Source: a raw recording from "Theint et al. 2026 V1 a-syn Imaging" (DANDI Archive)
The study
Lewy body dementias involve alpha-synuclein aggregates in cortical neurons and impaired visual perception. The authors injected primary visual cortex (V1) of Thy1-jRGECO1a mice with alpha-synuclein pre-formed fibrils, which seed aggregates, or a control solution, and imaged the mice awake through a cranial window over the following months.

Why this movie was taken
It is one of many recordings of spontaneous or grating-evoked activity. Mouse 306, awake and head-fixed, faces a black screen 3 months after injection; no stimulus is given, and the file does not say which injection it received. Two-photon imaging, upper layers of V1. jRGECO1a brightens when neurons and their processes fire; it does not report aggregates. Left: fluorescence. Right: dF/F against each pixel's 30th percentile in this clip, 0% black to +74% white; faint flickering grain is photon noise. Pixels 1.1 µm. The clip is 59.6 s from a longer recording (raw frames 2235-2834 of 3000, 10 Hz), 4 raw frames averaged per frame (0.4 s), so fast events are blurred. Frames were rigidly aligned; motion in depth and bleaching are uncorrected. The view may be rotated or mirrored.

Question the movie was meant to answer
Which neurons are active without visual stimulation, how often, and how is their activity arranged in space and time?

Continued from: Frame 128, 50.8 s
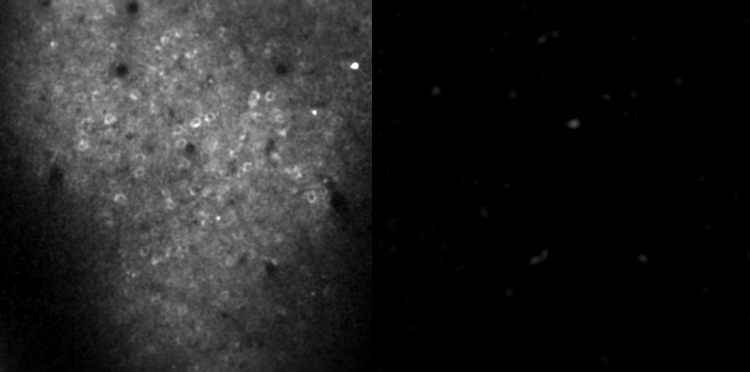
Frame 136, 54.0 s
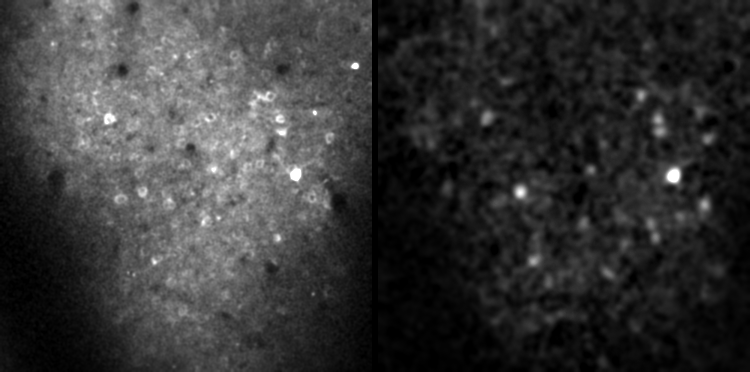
V1 rebuilds twice: a first rise collapses at 52.4 s, then a second grows into a group event led by one intensely active neuron. Neuropil is broadly raised at 51.6-52.0 s, and at 52.0 s one member of an upper pair of rings brightens strongly. The general fall at 52.4 s suppresses both, and neuropil stays about 7-9% below baseline until 53.2 s. At 52.8 s that ring cell brightens again with a scattered few, which suggests renewed spiking without strong common drive.

By 53.6 s lower neuropil recovers, and a soma near the large dark gap, previously a recognisable ring, becomes solid and very bright. It holds this level at 54.0 s as neuropil rises everywhere to about 10%, so a prolonged burst is likely. The compact lower cell is active again at 51.6-52.0 and 53.6 s, suggesting repeated recruitment.

The second-strongest soma at 54.0 s is the ring-shaped neuron of the lower cluster that burst at 3.2 and 40.8 s, so it too is probably firing again. Most resting rings stay in view, and a depth change is not needed to explain this final rise.

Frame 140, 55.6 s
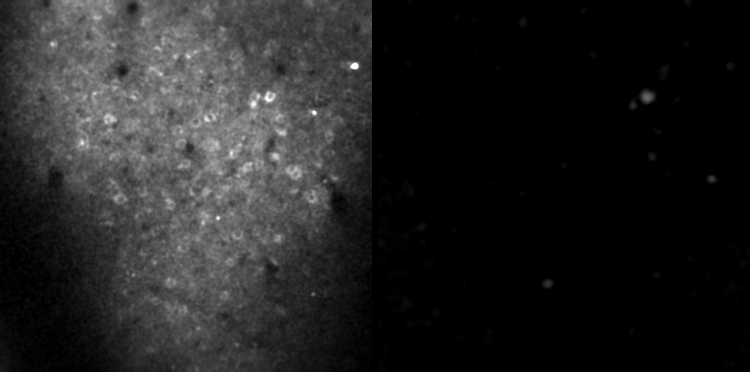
V1's group event breaks up within 0.4 s, activity shifts to lower tissue, and then nearly the whole patch falls below baseline again. The neuron that led beside the large dark gap weakens at 54.4 s and drops further by 54.8 s, and its solid body becomes a ring that is still visible at 55.6 s. Its burst is therefore ending in place, with a little firing probably left until 55.2 s. The second-strongest soma keeps most of its response through 55.2 s and loses it by 55.6 s. That is sustained firing that then stops, because calcium clearance alone would have dimmed it much sooner.

A lower soma peaks at 54.8 s, and the neuropil around it stays raised at 55.2 s, suggesting local drive. It was also active near 40 s, so it is probably a neuron being recruited again.

The final step takes neuropil to about 9% below baseline with resting rings sharply in place, so it again looks like lapsed drive rather than movement. Against it, one of an upper pair of rings strengthens, so it is probably starting to spike.

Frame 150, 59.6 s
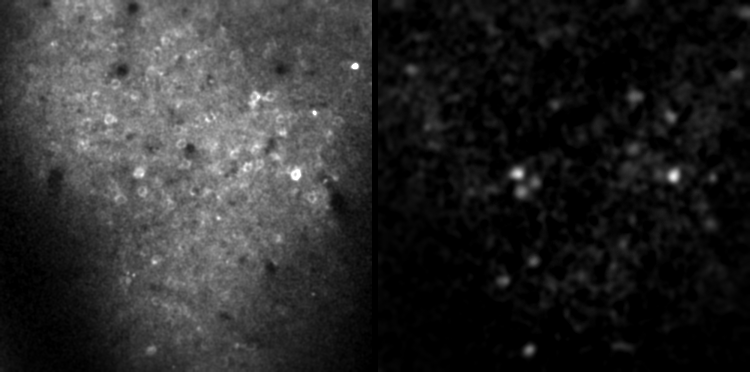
V1 builds a final group event around the upper pair of rings, falls nearly silent, then begins to rebuild as the clip ends. The cell that started rising at 55.6 s stays raised through the neuropil's dip at 56.8 s and peaks at 57.6 s as neuropil signal returns, so it fires for more than two seconds. By 58.4 s its response is gone while its ring remains, so it has stopped.

At 59.6 s neuropil recovers slightly. A ring near the large dark gap, the one that led at 53.6-54.0 s and was weakly active at 56.8 s, becomes solid and bright, probably a fresh burst. On the opposite side, a soma strong at 57.6 s leads again with two neighbours. The same cell led at 5.6 s and fired at 47.6 s, so it is probably a dim-resting neuron recruited repeatedly.

Over the minute, scattered neurons fire brief, sometimes repeated bursts, with changing casts during shared rises. Movement blurs the picture mainly at 16.8-18.0 and 29.2-30.0 s, and nothing here reveals which injection was given.

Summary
Thy1-driven jRGECO1a brightens as spikes admit calcium in V1 pyramidal neurons, while neuropil pools signal from many axons and dendrites. With no stimulus, recurrent circuits, thalamic input and behavioural state presumably supply the drive.

Over the minute, sparse firing alternated with shared rises whose membership changed, including 1.2, 2.8, 5.6, 10.0, 15.2, 20.4, 38.4, 44.0, 47.6, 49.6 and 54.0 s. The largest, at 16.8-17.6 s, lifted neuropil by about 30%. It was probably mostly real activity, but the brain moved during it, so its individual cells are uncertain. A second movement, at 29.2-30.0 s, barely changed neuropil.

Single neurons also burst outside shared rises, most strikingly a lower ring at 40.8-41.2 s. Other well-supported bursts came from one of an upper pair at 47.2 s, a central neuron at 49.2-50.4 s, and a soma by the large dark gap at 53.6-54.4 s. In V1 of Thy1-jRGECO1a lines the sensor's signal halves in about 0.11-0.18 s (PMC6181368), so responses held over several frames mean continued firing.

Abrupt falls of neuropil below baseline (18.8, 39.6, 46.0, 48.8, 50.8, 52.4, 55.6 s) left rings and vessels in place. They look like lapses in shared drive, not movement.

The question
The movie answers partly. Roughly 150 sites gave at least one clear transient in the minute. Typically about four were active per frame, and up to 12 at 49.6 s. Active sites had a median of two transients; about a quarter had four or more, and the busiest, such as the compact lower cell, more than ten. Most transients lasted one or two frames (0.4-0.8 s), the longest nearly 3 s. These are counts of calcium transients, not firing rates, and exclude the displaced frames at 16.8-18.4 s.

More cells were active when neuropil was high, but each shared rise recruited a different subset. Active cells were scattered: after removing the local neuropil, paired activity did not depend on distance, despite occasional clusters (15.6, 59.6 s). One clip from a mouse with unknown injection says nothing about alpha-synuclein's effect.

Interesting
1. Neuropil drops by 10% or more of baseline within one 0.4 s frame, several times in the clip. Falls crowd together late, but I find no clear rhythm. Similar falls occur in the other spontaneous recordings examined, including another mouse whose brain hardly moved, so they look like ordinary V1 dynamics. The deepest lull (18.8-19.6 s) follows the largest rise. Arousal in V1 causes depolarization then hyperpolarization (PMC5883328), which would fit, but behaviour is unseen; pupil and running records would test it.

2. Adjacent neurons can behave very differently: at 49.2-50.4 s one central ring is intensely active while its partner stays dim, and the upper pair leads in turn at 46.8-47.2 s. This suggests cell-specific input or excitability rather than drive shared equally by neighbours. I am confident of the selectivity, not its mechanism. Holographic stimulation of single cells or paired patch recordings could test connectivity.

3. The brightest compact body, near the edge, gives no response all minute. Sensor accumulation in lysosomes is known in these mice (PMC6181368), but autofluorescent material or an unhealthy sensor-filled cell is also possible. Spectral imaging, then matched histology for lysosomal and cell-health markers and for phosphorylated alpha-synuclein, would help identify it.

